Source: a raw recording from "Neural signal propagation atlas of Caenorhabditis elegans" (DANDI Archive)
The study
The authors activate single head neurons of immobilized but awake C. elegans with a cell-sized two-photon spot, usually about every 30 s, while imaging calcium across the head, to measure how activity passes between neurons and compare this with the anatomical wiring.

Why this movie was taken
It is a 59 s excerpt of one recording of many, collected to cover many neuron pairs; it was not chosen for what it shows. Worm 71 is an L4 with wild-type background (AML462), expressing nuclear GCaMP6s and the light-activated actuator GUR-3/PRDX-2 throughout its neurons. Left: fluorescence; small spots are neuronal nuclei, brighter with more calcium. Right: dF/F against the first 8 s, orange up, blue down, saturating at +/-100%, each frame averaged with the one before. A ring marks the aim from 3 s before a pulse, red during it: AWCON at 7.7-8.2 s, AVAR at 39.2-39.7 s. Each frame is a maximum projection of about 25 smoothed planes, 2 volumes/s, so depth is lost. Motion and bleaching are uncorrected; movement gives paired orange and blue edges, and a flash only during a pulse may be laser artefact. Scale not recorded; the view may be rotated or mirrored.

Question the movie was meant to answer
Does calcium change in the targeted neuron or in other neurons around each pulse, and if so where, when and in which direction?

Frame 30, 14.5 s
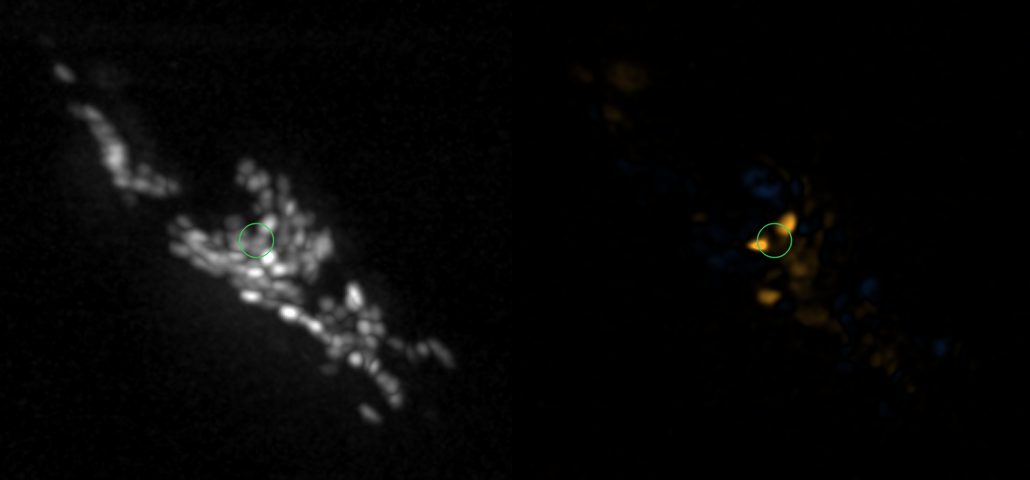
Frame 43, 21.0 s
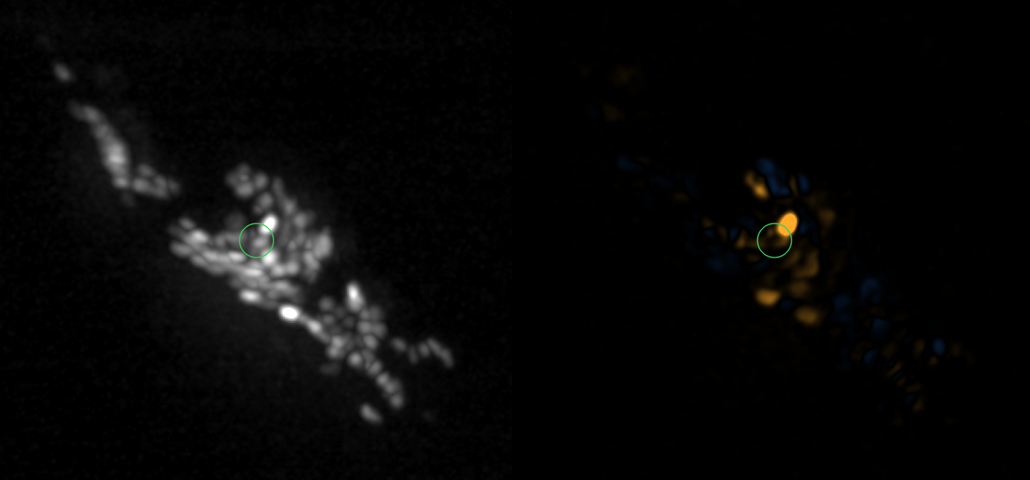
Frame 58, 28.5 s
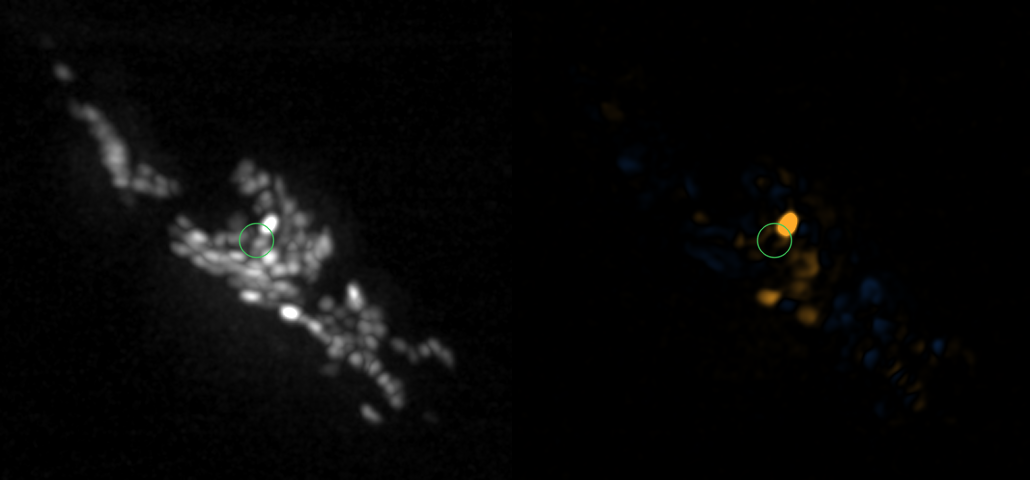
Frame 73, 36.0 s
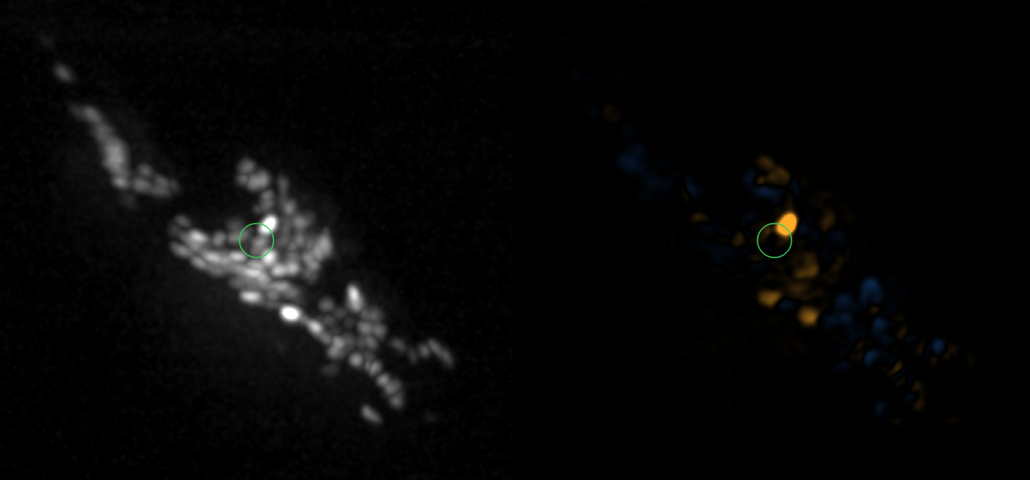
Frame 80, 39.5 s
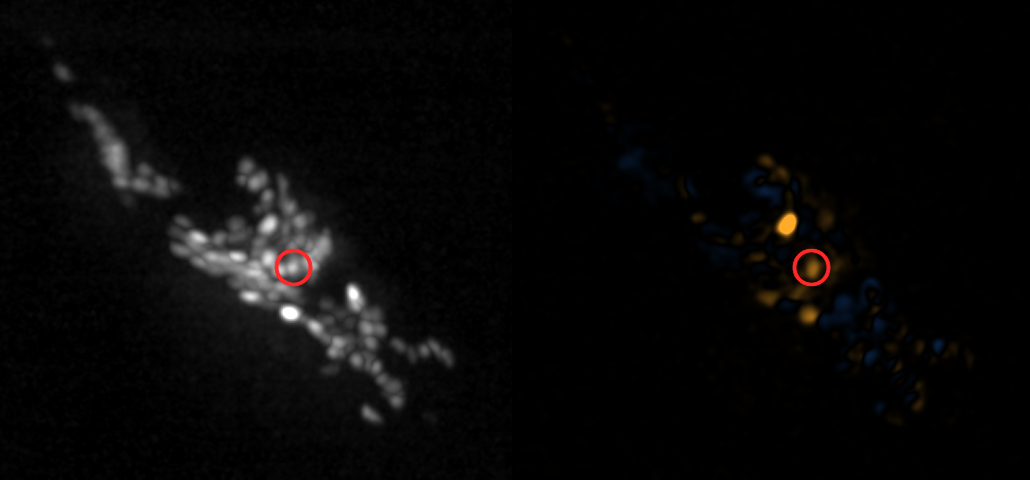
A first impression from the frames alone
Plateau lasting about 45 s that starts about 5 s after a half-second pulse. Seen: the nucleus begins to gain at about 13 s, climbs steeply to 16 s, then keeps dF/F saturated to 59 s while becoming one of the brightest nuclei in raw fluorescence. No matching loss beside it explains this as movement. Known: GCaMP6s unbinding alone should let the signal fall within seconds, and many C. elegans neurons hold graded or plateau depolarizations. Inferred: calcium entry continues, through an intrinsic bistable state, recurrent input or lingering GUR-3/PRDX-2 signalling. The late onset argues against simple direct drive. Saturation hides whether the level declines.

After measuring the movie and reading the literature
Half-second pulse, then a long-lasting calcium plateau
About five seconds after one half-second laser pulse, a neuron beside the aim in one worm became four to five times brighter in calcium signal and stayed bright for the remaining 45 seconds; late rises followed pulses in four of five other worms, but whether the pulse caused this one, and how, was not tested.

Tests that could not be run come first: no second AWCON pulse, sham pulse, actuator-free worm or named trace was available. Cause and mechanism are therefore untested.

What is seen is one cell after one pulse. A dim nucleus just outside the AWCON aim starts to brighten about five seconds after the pulse (half-rise 14.2 s) and is still bright at 59 s. Its centre moves under two pixels, and most neighbours stay level. The display clips it; unclipped pixels give a four- to five-fold rise and a possible 40% decline, though an unclipped flank does not fall.

Could the processing have made it? Onset was measured in the panel without frame averaging, and even and odd sweeps each show it. The maximum projection hides which depth the light comes from, so a very local depth change or an overlapping cell cannot be wholly excluded. The 59 s excerpt hides when the plateau ends and whether this cell does it unprompted.

Was the pulse responsible? Probably. In five other worms 16 of 18 upward steps begin within 10 s after a pulse, against 6.7 expected when each movie's events are rotated as a block (p=0.003); counted by pulse, 6 of 8 against 3.1 (p=0.034). Downward steps show no such grouping. The window was chosen after the events were seen, and little time before pulses was available. Against it, another cell in this clip was climbing before the pulse, and no separate response at the aimed spot could be established.

The late start recurs in 4 of 5 other worms. The length recurs less: plateaus of 24 s or more within 10 s of a pulse appear in 2 of 5 (7 cells). A late start does not exclude direct drive: two of three cells on the ring in other movies rise 2-6 s late and hold. The third rises at once and fades in 11.5 s. Whether our cell is target, neighbour or downstream partner stays open.

The nearest paper is the source, PMC10632145. It reports low spontaneous activity at this light and variable time courses, pooled over 30 s. Bistable and sustained states are already known in worm neurons. What may be new is this one plateau outlasting the 30 s spacing. Since F0 is taken from the 30 s before a pulse, such plateaus would enter the next baseline; that consequence is inferred, not measured.

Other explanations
1) Downstream cell held up by synaptic, peptide or recurrent input: about 45%. FOR: follows an earlier transient across the ring (10.4 then 14.2 s); cells 16-60 raw px from the ring also rise late elsewhere. AGAINST: no identity, no wiring. 2) Target itself, or a neighbour receiving stray light, with a slow own response: about 30%. FOR: in other movies 2 of 3 cells within 3 raw px of the ring rise 2 and 5.8 s late and hold to the clip's end. AGAINST: the third, in 16073344, rises at once and lasts 11.5 s, so direct drive can be fast and brief; our cell is about 1.5 nuclear widths off the ring; the paper reports that most close neighbours do not respond. 3) Spontaneous change that happened to follow the pulse: about 22%. FOR: cell (250,296) ramps before the pulse; one pulse only. AGAINST: low spontaneous activity reported; clustering after pulses, no clustering of downward steps. 4) Movement, depth change, laser flash or display: about 3%. AGAINST: stable centre, steady neighbours, rise in both sweep parities, onset 4-5 s after laser off. A depth change confined to one nucleus cannot be fully excluded from a projection.

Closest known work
Nearest: PMC10632145 (opened), same recordings, pulses and GCaMP; differs in giving pooled 30 s responses. Left as possibly new: a single cell's plateau outlasting 30 s after a pulse aimed at AWCON, in one worm. PMC11228852, TWISP (opened): same strain; Fig. 8 (not seen) shows population activity with pulses; says GUR-3 may act through second messengers or as a channel, and that GUR-3 transients have rise and fall times similar to odour-evoked ones. PMC6602206 (opened): model in which RMD stays depolarised after a brief step and AWCON shows a plateau during current; same idea, but modelled voltage. PMC6193023 (opened): sustained AIB calcium through GLR-5 under strong quinine; differs in stimulus, and our cell is unidentified. PMC6401061, PMC8139836 (abstract only): regenerative ASEL depolarisation; AIY activity sustained by motor feedback.

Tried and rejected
Movement into place, laser flash, repeated frames: not supported. Sweep alternation: rejected, both parities show the rise. Two-frame averaging: rejected as cause, because onset was measured in the unaveraged left panel. Strictly flat plateau: doubtful, fit declines but flank does not. Late onset as evidence against direct drive: not upheld, though 1 of 3 on-ring cells was fast. Separate response at the ring centre: not established. Earlier count of long plateaus in 3 of 5 movies: narrowed to 2 of 5, since the third started about 10 s after its pulse.

